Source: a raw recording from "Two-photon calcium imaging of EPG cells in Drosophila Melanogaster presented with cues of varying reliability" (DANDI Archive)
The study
The authors image EPG neurons, the head-direction (compass) cells of the Drosophila central complex, in head-fixed flies walking on an air-supported ball with visual and/or wind cues. They ask how cue reliability shapes the head-direction signal and how cues are combined and learned.

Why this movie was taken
It is one of many recordings in the collection, not chosen for what it shows. Adult female fly 62 (60D05/GCaMP7f) sees a bright stripe rotating in open loop, independent of her turns; its speed, direction and position are not in the file. GCaMP7f brightens with calcium, a proxy for activity. The protocerebral bridge runs across the frame; each half maps the full circle of directions. Top: fluorescence, mean of 12 planes. Bottom: same view, rise above each pixel's 20th percentile in this clip; leftover brain movement also shows there. 138 frames, 0 to 29.88 s (about 0.22 s apart, 2 volumes averaged each). Heading, given every 1 s to 27 s, changes little until about 2 s, then reaches -225 degrees by 12 s and -438 by 27 s, with reversals. Rigid in-plane motion correction (up to 7.6 raw px); depth is lost, bleaching uncorrected, scale unrecorded, orientation possibly mirrored. Other bright spots are not identified.

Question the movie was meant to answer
How is EPG activity distributed along the bridge over time while the stripe rotates and the fly turns, and does it change with either?

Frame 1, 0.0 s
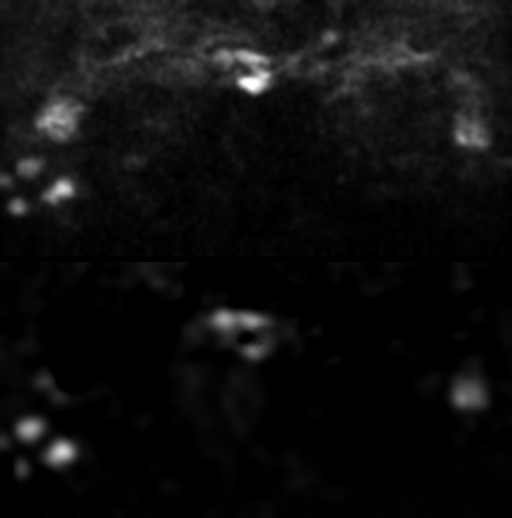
EPG neurons are the fly's compass cells. From other work, each has dendrites in one wedge of the ellipsoid body and sends an axon to one glomerulus of the protocerebral bridge. Recurrent excitation and broad inhibition confine activity to one bump on the ring, which self-motion signals shift as she turns and visual input, through ring neurons, anchors to landmarks. Because each half of the bridge carries a full copy of the circle in the same order, one bump should appear twice, about eight glomeruli apart. The open-loop stripe is the test: it moves independently of her turns, so visual and self-motion signals can disagree about heading.

She is barely turning now, and calcium is raised in medial glomeruli beside the midline and at the bridge's far end in one half, while the stretches between stay dim. That spacing fits paired copies of one bump lying near where the map wraps around. The opposite end glows in fluorescence but rises little above its own baseline, so it is probably less active than its raw brightness suggests. The round spots below that end also rise; they may be cell bodies, but their identity is unknown, as is that of the bright patch just below the midline. One frame cannot tell whether stripe or self-motion sets this position.

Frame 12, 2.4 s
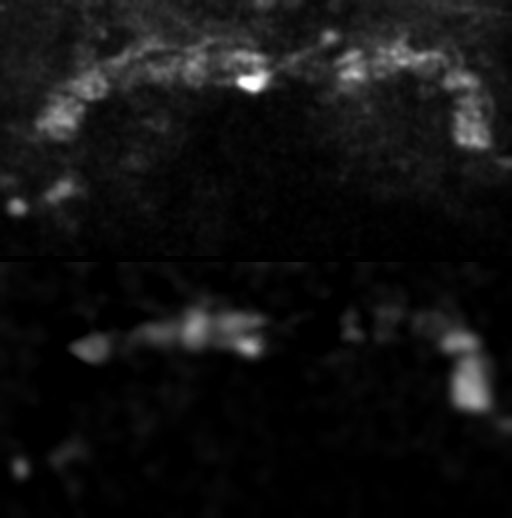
The compass holds its bump near its starting place while she barely turns, wobbles once, then redistributes activity as her heading begins to change at about 2 s. From 0.4 to 2.0 s the EPGs keep calcium raised in the medial glomeruli of one half and at the far end of the other, even though the stripe is rotating. That hints at weak visual control, but its speed is unknown and 2 s is short. The hold is also imperfect: at 1.5 to 1.7 s this pair falls by about a third while the outermost glomerulus of the first half and a medial partner in the other rise weakly. Her heading is nearly flat then, so the stripe may be tugging at the bump, or the brain may have moved.

By 2.4 s calcium has spread laterally in the first half and, more weakly, toward the midline in the other, while the original sites dim slightly. Two copies in the same order should shift the same way along the bridge, as these do. The second glomerulus from the first half's far end and its partner also rise, ahead of a dimmer stretch between, so part of the bump may be jumping. Probably self-motion input is pushing it and slow GCaMP decay leaves a trail; movement in depth could contribute.

The round spots' early signal faded within 0.4 s as the far bridge end brightened, so brain movement may explain much of that first-frame pattern.

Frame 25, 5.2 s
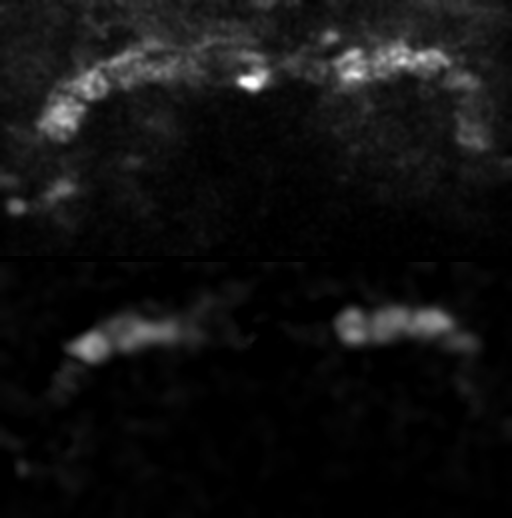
The compass bump does not drift steadily: both copies waver, return close to their starting positions, then move through the wrap-around of the map. By 2.8 s EPGs in lateral glomeruli of one half and the most medial visible glomeruli of the other brighten while earlier sites fade. Calcium then falls along the whole bridge at 3.3 s, and by 3.9 s activity is back beside the midline and at both far ends.

By 4.4 s it has passed from those ends to glomeruli about half a bridge apart, and by 5.2 s it has extended from there toward the midline in one half and away from it in the other. That is the same direction along both copies, as expected of one bump, so the shift at 2.4 s was not the start of a sustained drift.

Self-motion input is a likely driver, since her heading is now changing, but the rotating stripe could contribute. The brief dimming may be a weakened bump or brain movement in depth.

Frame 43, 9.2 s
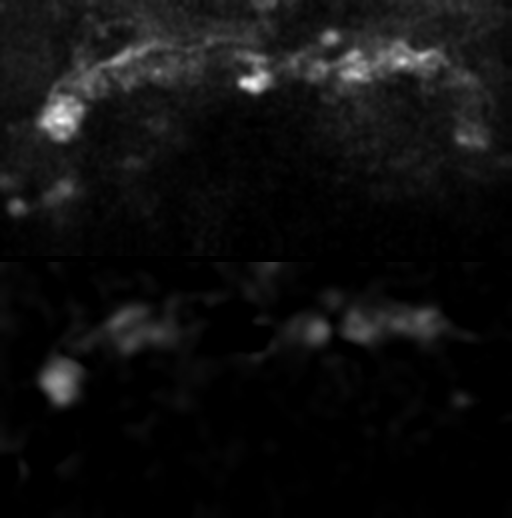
The compass bump dwells in one part of the map and leaves it only in part, for a few tenths of a second, through the wrap-around. At 5.9 s EPGs in about three neighbouring glomeruli of each half are strongly active. At 6.5 s both copies weaken and calcium rises at one far end of the bridge. By 6.8 s the original groups have largely recovered, while the opposite far end and a glomerulus nearer the midline start to fill. These peak at 7.4 s as the original groups dip again, and by 7.9 s the original groups are bright once more.

At 9.2 s another departure is under way: calcium rises at one far end and beside the midline in the other half, a matched pair, while fainter signal lingers at the old sites, probably partly GCaMP decay. This comes about 2 s after the 7.4 s peak.

These departures could be full circuits or swings out and back, with one peak growing as another shrinks. A circuit in about 2 s would outpace her average turning, favouring stripe drive, so my early hint of weak visual control is less secure. Reversals in her turning remain possible, and brain movement may add to the dimming at 6.5 s, when the midline patch also changes.

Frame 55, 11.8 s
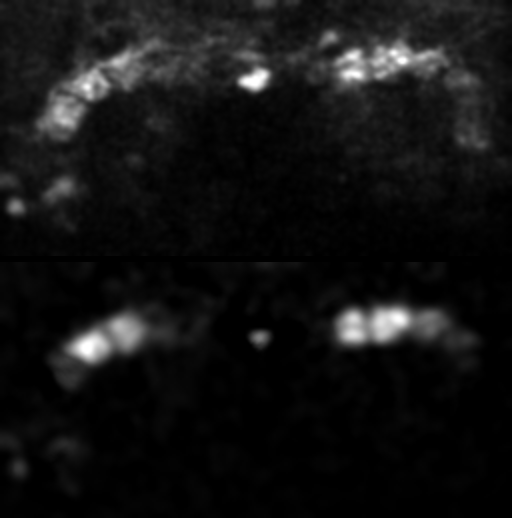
The compass now alternates between two neighbouring parts of its map, and both copies of the bump switch together. By 10.0 s EPGs one to three glomeruli in from a far end of the bridge are strongly active, matched by a lateral group in the other half. At 10.9 to 11.3 s calcium concentrates in that far end and beside the midline, and by 11.8 s the 10.0 s pattern is back.

No sampled pattern places a strong bump elsewhere on the map, so short swings describe this better than the full circuits I considered at 9.2 s. The repeated return also shows that the bump is not simply accumulating her net turning. The edge pattern has now peaked near 7.4, 9.4 and 11.1 s, about 1.9 s apart. In two other flies of this study shown an open-loop stripe, bridge activity cycles with the same period, so the stripe probably paces these swings too, even if it does not carry the bump all the way round. Self-motion competing with the stripe could hold it back.

The near-complete loss of signal within about 0.4 s is no faster than in a fly whose bump circles steadily, so it can be neural. The unidentified midline patch brightens too at 11.3 s, so brain movement in depth may add a little.

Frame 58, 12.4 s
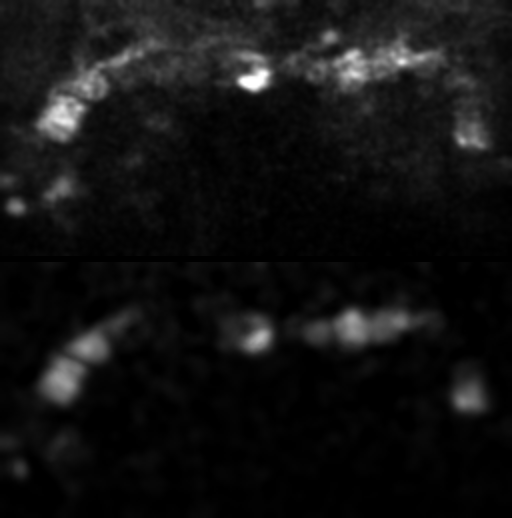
The compass bump shifts through the wrap-around of the map by recruiting neighbouring EPGs, and this time the handover is gradual. In one half, calcium falls in the third glomerulus from the far end, then in the second, while the outermost rises until it matches its neighbour by 12.4 s. In the other half, the lateral part of the group fades and activity extends toward the midline. Both copies therefore move the same way. From 12.0 to 12.2 s, signal also appears at the opposite far end and beside the midline, where copies crossing the wrap should re-enter.

This orderly shift favours real bump movement over motion in depth, although the overall weakening could reflect either, and GCaMP decay probably widens the profile. The midline patch again brightens as the bump reaches the wrap, so it may include calcium from adjacent medial glomeruli; I may have leaned too heavily on it as a sign of movement. Self-motion and stripe drive remain inseparable here.

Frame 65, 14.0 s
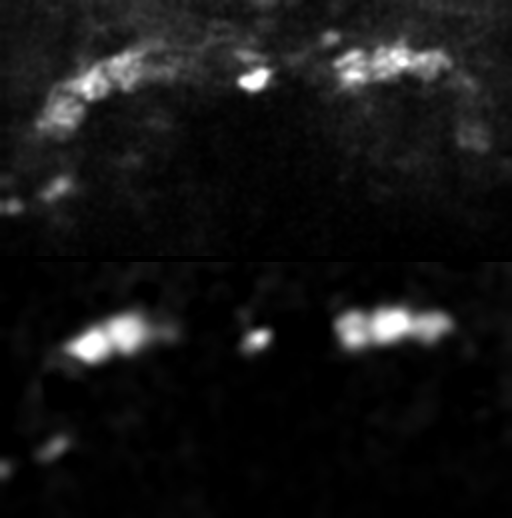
The compass bump completes another swing: it slides to the edge of the map, pauses there, then returns strengthened. From 12.4 to 12.9 s EPGs in the second glomerulus fall quiet while the outermost stays active, and in the other half activity shrinks to a medial glomerulus. This narrow pair holds through 13.1 s, supporting a real shift. The opposite far end faded by 12.6 s, so the re-entry I suggested at 12.4 s was not a completed crossing.

At 13.5 s that end rises again, but the unidentified spots jump and the image blurs, so brain movement makes this less certain. By 13.7 to 14.0 s calcium moves back to the second and third glomeruli and a three-glomerulus lateral group in the other half. No bump appears in the intervening positions, again favouring a swing over a circuit. The rebound probably reflects stronger input to the ring, from self-motion, the stripe or both.

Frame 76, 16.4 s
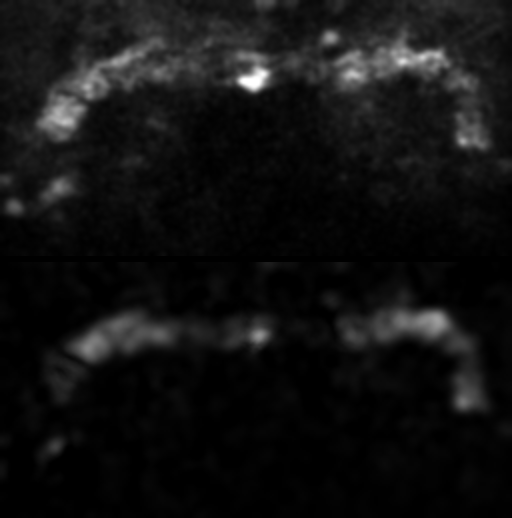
The compass bump peaks, then weakens and spreads over much more of the map. By 14.8 s calcium is strongest in the third and fourth glomeruli from the far end in one half and has shifted laterally in the other, so both copies move the same way, opposite to the 12.4 s swing. The outermost glomerulus rises briefly at 14.4 and 15.3 s, and each time the medial glomerulus that partners it rises too, more weakly. Part of the bump therefore seems to touch the map's edge again while the main peak stays put, although the flickering round spots at 14.4 s mean brain movement may add to it.

From 15.5 to 16.4 s the peaks fade while EPGs at the opposite far end gain calcium and faint signal reaches toward the midline in the first half. These are matching positions, so one broadened bump explains them better than two unrelated changes. Activity now spans positions I had called empty, so a crossing by this route is again possible, though incomplete. Falling drive may have loosened the bump, or a new one may be forming as the old decays; neither stripe nor turning can be credited, and movement in depth could add to the dimming.

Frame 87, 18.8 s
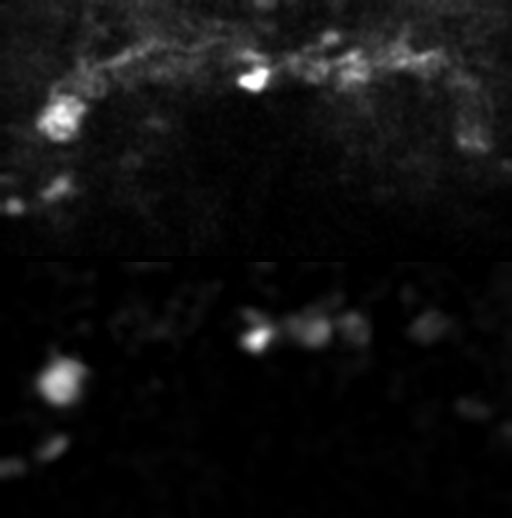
The compass bump now appears to travel around the map rather than just swing near its edge. At 16.8 s EPGs in the outermost glomerulus of one half and a medial glomerulus of the other are active. By 17.2 s calcium has spread over the second to fourth glomeruli and the other half's lateral group, and by 17.4 s a second peak has formed beyond them, in glomeruli toward the midline and approaching the opposite far end. The most medial glomeruli and that far end dominate at 17.7 to 17.9 s; after a weak, broad pattern at 18.3 s, the 16.8 s pair returns by 18.5 to 18.8 s.

This same-direction order in both copies, with the stretch between filled on the way, fits a circuit lasting just under 2 s, so I dismissed circuits too readily at 11.8 s. Her net turning is far slower, making stripe drive more likely, though its speed is unknown. The second glomerulus stays bright while the new peak forms, which suggests a partial jump, blurred by GCaMP decay; brain movement may exaggerate the outermost glomerulus's abrupt changes.

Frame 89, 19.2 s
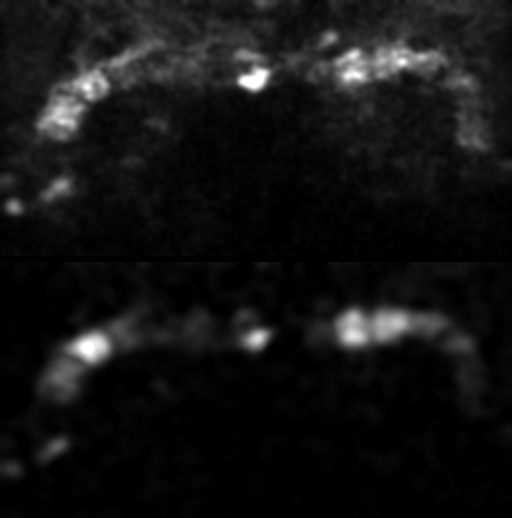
The compass bump leaves the map's edge and moves into neighbouring EPGs, strengthening as it goes. In one half the outermost glomerulus dominates at 18.8 s, shares activity with the second at 19.0 s, and has lost about a third of its signal by 19.2 s, when the second is brightest. In the other half, calcium leaves the medial glomeruli and builds in the next groups laterally. Both copies move the same way. The unidentified spots hold nearly still, so this is probably real bump movement, with GCaMP decay leaving the trail.

This repeats the step after 16.8 s, supporting a second lap, but the start of a short swing would look the same. If each glomerulus covers about 45 degrees, one step in 0.4 s is roughly 100 degrees per second, well above her average turning. That favours stripe drive, though a brief fast turn could do it. At this pace a lap would take about 3 s, so the 2 s circuit I proposed at 18.8 s would need faster stretches or jumps.

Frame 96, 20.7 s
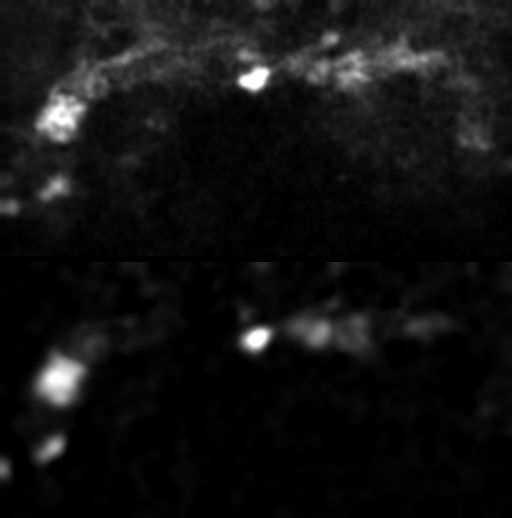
The compass bump thins out at the second glomerulus and ends up back at the map's edge, and whether it turned round or went on cannot be settled. EPGs in the second glomerulus stay dominant through 19.4 s, then lose calcium as the outermost takes the lead from 19.6 to 20.1 s. The two are nearly equal at 20.3 s, and by 20.7 s the outermost clearly dominates. In the other half, the lateral group fades and weaker activity shifts toward the midline, so both copies are again at the edge.

From 19.4 to 20.1 s calcium also rises at the opposite far end and beside the midline, and fades by 20.5 s. It comes after the second glomerulus's peak and before the outermost's, the order seen in the lap after 16.8 s. This could be a weak second lap passing while the main bump lags behind, or a bump that broadens, splits briefly and swings back.

The edge is regained about 1.9 s after 18.8 s, so the pace holds even though the far-end pair is weak. A stripe turning steadily one way could set that pace without fully carrying the bump; self-motion may hold it back. At 20.7 s the unidentified spots brighten and one shifts, so brain movement may exaggerate the last change.

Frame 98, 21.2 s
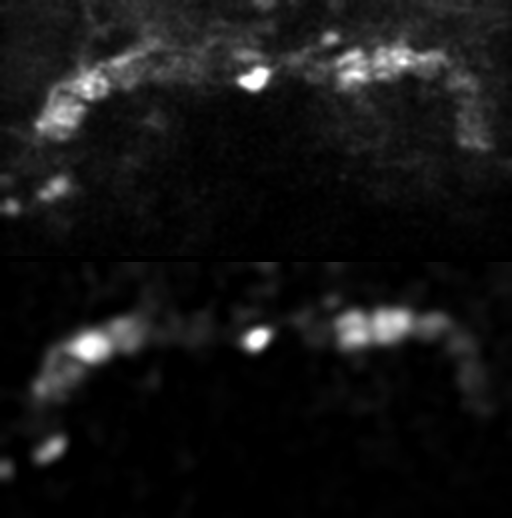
The compass bump leaves the map's edge again in a quick step. Through 20.9 s EPGs in the outermost glomerulus stay dominant, paired with weaker medial activity in the other half. By 21.2 s the second glomerulus has taken over, with the third weaker. In the other half, calcium leaves the most medial group and becomes strong in the next groups laterally, so both copies move the same way.

Similar steps followed 16.8 and 18.8 s, so departures recur about every 1.9 s. Her net turning gives no obvious reason for that rhythm, and turning that alternates at this pace should leave some zigzag in her 1 s headings, which show none that is clear. A periodic influence from the stripe is therefore more plausible than rhythmic turns. The weak return at 20.7 s shows only that the stripe, if it sets the pace, does not carry the whole bump with it each time.

The outermost glomerulus and its medial partner lose about half their signal together within 0.22 s while their neighbours rise, and the unidentified spots barely move, supporting real bump movement.

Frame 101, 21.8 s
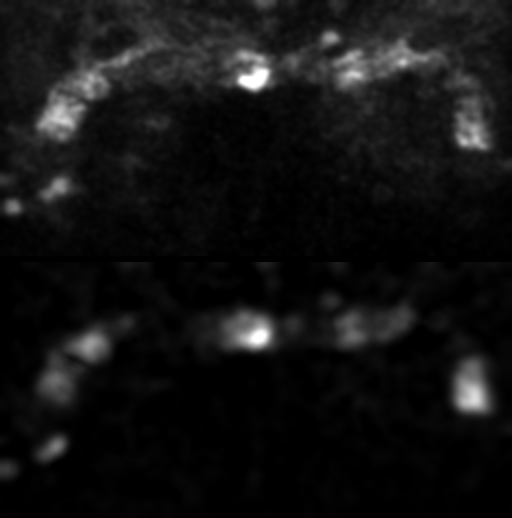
The compass bump fades from the second glomerulus and re-forms across the wrap-around of the map in about half a second. From 21.2 to 21.6 s the active groups shrink: calcium leaves the third glomerulus in one half and the outermost gains relative to the second, while the other half's lateral group fades from its lateral side. By 21.6 s EPGs at the opposite far end and beside the midline in the first half start to rise. By 21.8 s they dominate, and the old pair is fading.

The route is unclear. A slide back through the edge should raise the outermost glomerulus's medial partner, which instead falls slightly; a slide onward should fill the intervening lateral glomeruli, which stay dim. A jump fits both facts, with the old peak shrinking as the new one grows. At 17.2 to 17.4 s those intervening glomeruli were active on the way to the same sites, after a similar delay, so this may be the same lap with its weak stretch skipped, and the stripe remains a likely pacemaker.

The unidentified spots stay nearly still, so this is probably neural. The overlap of old and new peaks probably reflects GCaMP decay, or two briefly competing bumps.

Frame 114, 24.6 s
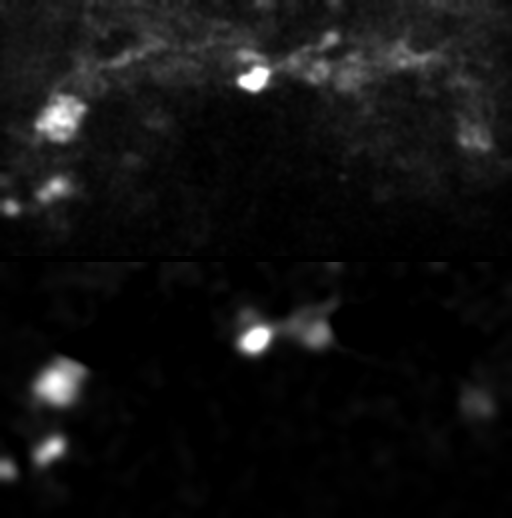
The compass repeats nearly the same sequence twice, about 2 s apart, at a part of the map that spans the wrap-around. By 22.2 s EPGs at the far end reached at 21.8 s dominate; by 22.7 s they fade while the opposite outermost glomerulus and its medial partner gain calcium. By 23.1 s activity reaches the second glomerulus and lateral partners, but matched far-end and medial sites are already raised again. These peak at 23.3 s and then fade, the far end nearly gone by 24.4 to 24.6 s as the outermost pair returns.

The order is the same both times: outermost, second, far end, outermost. A swing back and forth across the edge should excite the outermost glomerulus twice per cycle, yet it peaks about once, though it stays active in between, as at 23.8 s. Repeated one-way laps that jump a weak stretch fit better, and the separated peaks at 23.1 s also favour a jump. The regular rhythm continues while her heading changes by only a few tens of degrees in all and shows no clear alternation from second to second, so periodic stripe input is the better explanation.

The midline patch stays bright as the far end fades, so it does not reliably report that copy.

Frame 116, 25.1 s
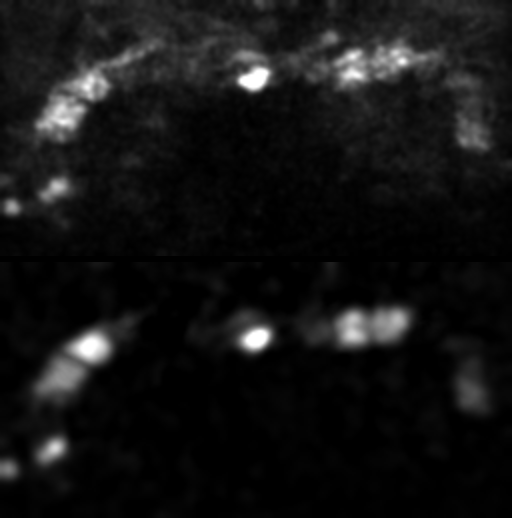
The compass bump leaves the map's edge again, and both copies hand over smoothly between neighbouring EPGs. In one half the outermost glomerulus dominates at 24.6 s, the second joins more weakly by 24.9 s, and by 25.1 s the second is strongest while the outermost fades. In the other half, calcium leaves the medial glomerulus and builds in the next two groups laterally. With the unidentified spots nearly still, opposite changes in adjacent glomeruli are hard to explain by movement in depth.

The second glomerulus has now been recruited near 17.2, 19.2, 21.2, 23.1 and 25.1 s, on average every 1.9 to 2 s. Two other flies of this study show a 1.9 s cycle along the bridge under an open-loop stripe, although their turning differed, so a shared visual pacemaker is the likeliest cause. Her 1 s headings show no clear alternation at that pace. The weak cycle around 20 s did not disturb the rhythm, as expected if something outside the ring sets it.

Faint calcium at the opposite far end and beside the midline may be a weak competing pair, but it is small.

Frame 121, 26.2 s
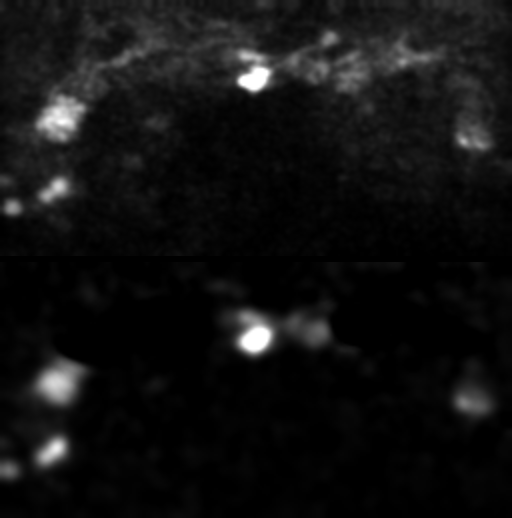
The compass bump draws back to the map's edge and straddles the wrap-around instead of continuing outward. By 25.3 s EPGs in the second glomerulus lose calcium, leaving the outermost at least as strong, and the other half's active group fades from its lateral side first, so both copies retreat toward the edge together. The opposite far end and its partner beside the midline strengthen through 25.7 s, so the pair I called weak at 25.1 s became a substantial part of the bump. That pair then declines, and by 26.2 s the outermost glomerulus dominates again, with a faint most-medial partner.

The outermost EPGs stay active throughout and the intervening lateral glomeruli stay dark. This alone fits a brief swing across the wrap, or two competing bumps that overlap. But the far end peaks after the second glomerulus and before the outermost regains sole control, the same order as in earlier cycles, so a lap that skips the weak stretch remains possible. Outermost dominance again returns within about 2 s while her sampled heading hardly changes, so the rhythm points to the stripe more than to turning. The nearly still unidentified spots argue against movement as the main cause.

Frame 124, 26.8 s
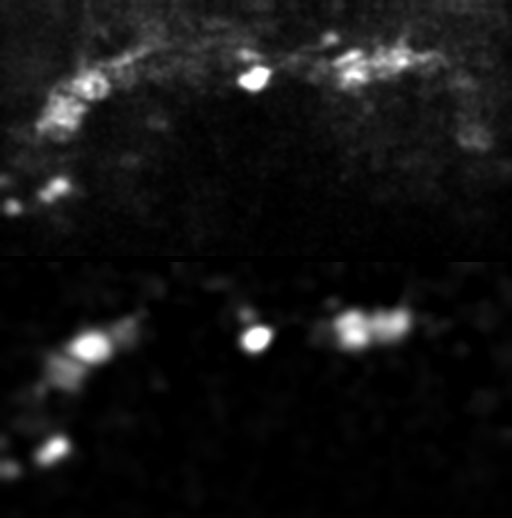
The compass bump leaves the map's edge again, and both copies hand over between neighbouring EPGs within about 0.4 s. Activity holds in the outermost glomerulus and its medial partner through 26.4 s, while the weak signal at the opposite far end dies away. By 26.6 s EPGs in the second glomerulus join, as calcium in the other half spreads from the medial glomerulus into the next two groups. By 26.8 s the second dominates with the third faintly recruited, and the two lateral groups are strong while their medial neighbour is nearly silent.

Since 25.7 s, activity has passed from the far end, across the wrap and outward in one direction, as a lap would require, though a returning swing fits equally well. This departure comes about 1.7 s after the last, within one 0.22 s frame of the usual 1.9 s, so the rhythm holds as well as it can be measured here. That keeps periodic stripe drive as the simplest cause. The steady unidentified spots support real bump movement, and the growing calcium suggests stronger drive once the bump leaves the edge.

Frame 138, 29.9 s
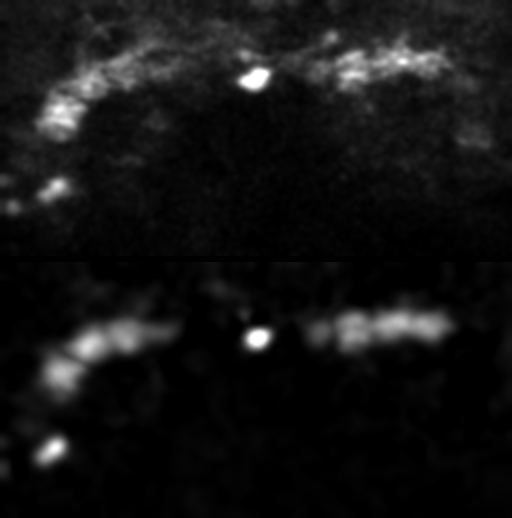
The compass bump largely stops travelling, then broadens over neighbouring EPGs. From 26.8 to 29.4 s calcium stays mainly in the outermost two glomeruli of one half and the matched groups of the other, with only a modest lean: the outermost gains the lead by 28.4 s and the second retakes it by 28.8 s. The opposite far end and its partner beside the midline rise briefly at 27.3 s and faintly at 29.4 s. These stay in step with the earlier cycles, so the 1.9 s rhythm persists, but weakened. Because the main bump hardly moves, they look more like a competing pair than a lap. The ring may be keeping its own bump while the periodic input only tugs at it.

By 29.9 s the third and fourth glomeruli join while the outermost stays active, and the other half extends laterally to match. GCaMP decay could hold the old sites, but the leading edge needs new recruitment. The second glomerulus peaks as high at 29.2 s as at 26.8 s and drops only as the bump broadens, so the stronger drive I suggested at 26.8 s was not specific to leaving the edge. Heading is not given after 27 s, so her turning cannot be checked here.

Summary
EPG neurons are known from other work to form a ring attractor: recurrent excitation and broad inhibition hold one activity bump, which self-motion and visual inputs move. The bridge carries two copies of that ring, and here calcium usually rose in two matched places that moved in the same direction, as at 11.8 and 19.2 s. While she barely turned (0 to 2 s), the bump stayed near the map's wrap-around with one weak wobble at 1.5 s. From about 3.7 s the map's edge was re-excited every 1.9 s or so to the end of the clip, followed by its neighbours. Before 16 s this mostly looked like short swings; the bump peaked at 14.8 s and then weakened and broadened at 15.5 to 16.4 s. From 16.8 to 18.8 s it made what looks like one full lap, and until 27 s it kept cycling in the same order, outermost, second, far end, outermost, skipping a weak stretch of the map. After 26.8 s it mostly dwelt in place, and by 29.9 s it had spread over three to four glomeruli per half. GCaMP decay and brain movement in depth probably blurred some steps.

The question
The movie answers this partly. It clearly shows the distribution: EPG activity is usually confined to a few glomeruli per half, in paired copies (11.8, 19.2, 29.9 s), sometimes broad or split across the wrap-around (16.4, 23.1 s). It also clearly changes over time. The link to turning is weak: larger movements began as her heading began to change, but the bump kept returning to the same sites while her net heading passed a full circle, so it did not simply add up her turns. The stripe probably sets the 1.9 s rhythm. Two other flies in this protocol show the same period, one of them circling the bridge steadily, and another fly circles every 3.9 s, although they all turned differently. Her 1 s headings show no clear alternation at that pace. Proof is missing because stripe position is not in the file, and control is incomplete: the main bump often lagged or stayed put, and in another recording of this same fly it hardly cycled at all.

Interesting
First, the edge of the map was re-excited about every 1.9 s through nearly the whole clip, not just late. I am confident of the rhythm and fairly confident that the stripe paces it, less so of why the bump follows only in part. Self-motion signals may compete with weak visual input. Aligning activity with stripe position and full-rate heading, and varying stripe speed, would test it.

Second, strong bumps favoured the map's edge and its neighbours, while glomeruli on the far side of the map were rarely strongly active, so laps seem to jump across them. Weak expression there is unlikely to be the whole reason, since the same glomeruli are strongly active in this fly's other recording. Uneven visual input to the ring could make some positions more stable. Confidence is moderate; longer recordings, darkness and imaging of the ellipsoid body would help.

Third, the midline patch rose well above its baseline late on, and stayed bright at 29.9 s when the adjacent medial glomeruli were quiet. Its slow changes closely follow those of the round spots, which favours slow drift in depth, though a separate active structure is possible. Confidence is low; a static second fluorophore and anatomical labelling would separate these.

